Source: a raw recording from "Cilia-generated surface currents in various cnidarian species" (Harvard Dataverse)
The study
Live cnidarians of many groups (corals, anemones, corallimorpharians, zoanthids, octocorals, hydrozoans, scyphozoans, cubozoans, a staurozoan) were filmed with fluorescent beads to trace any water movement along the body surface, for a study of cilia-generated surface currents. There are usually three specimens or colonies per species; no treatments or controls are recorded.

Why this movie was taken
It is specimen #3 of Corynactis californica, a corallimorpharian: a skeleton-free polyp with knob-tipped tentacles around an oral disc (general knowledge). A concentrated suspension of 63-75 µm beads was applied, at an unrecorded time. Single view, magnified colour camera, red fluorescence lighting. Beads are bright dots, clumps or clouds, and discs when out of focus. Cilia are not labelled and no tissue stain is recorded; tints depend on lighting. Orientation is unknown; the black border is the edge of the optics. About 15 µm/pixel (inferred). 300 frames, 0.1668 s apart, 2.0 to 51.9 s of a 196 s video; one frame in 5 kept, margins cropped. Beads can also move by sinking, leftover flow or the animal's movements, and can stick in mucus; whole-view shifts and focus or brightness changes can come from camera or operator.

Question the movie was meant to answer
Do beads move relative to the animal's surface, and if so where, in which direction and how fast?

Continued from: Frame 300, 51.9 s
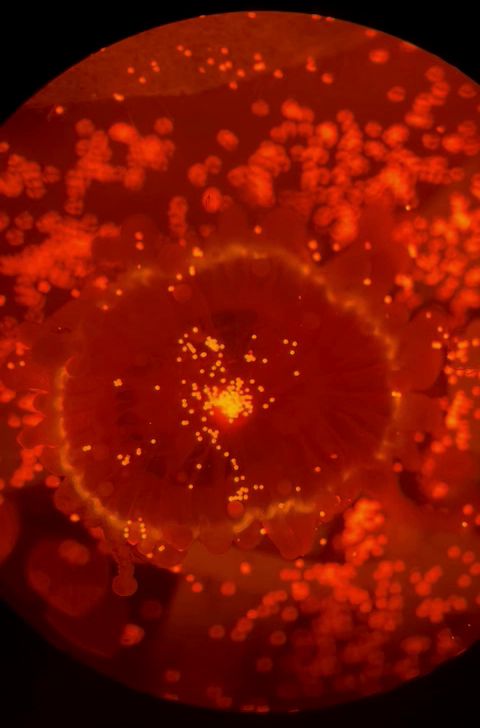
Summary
The *Corynactis* polyp both sheds beads from its oral disc and gathers them at a probable mouth. At 2.0 s beads dust much of the disc. From about 3 to 17 s most beads on the loosely dusted side move outward to the rim at 0.03-0.05 mm/s (inferred scale), while beads from the dense band and a few narrow tracts move inward; the central pile's bright area roughly doubles by 17 s. The outward movement fades by about 20 s and stops by 23-25 s. At 25.9-27.0 s the mouth region gapes and its beads shift, probably by local muscle action. By 28-33 s beads approach from most directions. Transport then slows: most disc beads hardly move, a few tracts still run at 0.05-0.1 mm/s, and one bead knot slides sideways. The margin largely holds position, so whole-disc contraction is not the motor. Cilia moving mucus or near-surface water are a likely driver, as in black corals, where ciliary flow carries particles to the mouth (PMC13319206), but they are not visible here. Disc slope and leftover flow remain alternatives, especially for the early outward phase. Swallowing was never seen.

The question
Partly answered. Beads clearly move relative to the oral disc. Direction depends on sector and time: on one side inward throughout, mostly 0.05-0.2 mm/s with lone beads at 0.3-0.4 mm/s; on the other side first outward, then weakly inward. The disc therefore empties by loss over the rim as well as by condensation at the mouth: on the scatter side, about two thirds of the beads between mouth and outer disc had gone by 20.7 s. Opposed inward tracts and a fanned outflow argue against one parallel stream, and a steady margin argues against contraction. In specimen 1, beads also drift outward in several sectors early and weakly inward later, but its central group loosens instead of packing, so a steady gathering current is not general. The cause stays open because cilia are unlabelled, disc slope is unknown and there is no control. Speeds depend on an inferred scale; tentacle and column surfaces are not resolved.

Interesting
1. Beads on one side reverse from outward to inward between about 18 and 28 s, including a touching pair followed through the turn. Sure of the reversal, unsure of its cause: ciliary drive, disc shape or fading leftover flow could each change. Test by imaging cilia and disc profile together, with and without ciliary arrest, starting before bead delivery.

2. Blurred beads cross at 0.3-0.5 mm/s while disc beads move more slowly, sometimes the opposite way (27.0, 39.2 s). A thin surface layer may be driven separately from the water above. Moderately sure; bead height is inferred from blur. Test with side-view particle tracking, comparing level, tilted and cilia-inhibited polyps.

3. A dark opening widens and closes beside the pile at 25.9-27.5 s, yet the pile persists at 51.9 s. The mouth might sample or reject inedible beads, though some could have entered unseen. Fairly sure of the opening, unsure of its meaning. Test by offering plain and food-coated beads, counting gapes and checking the gut.

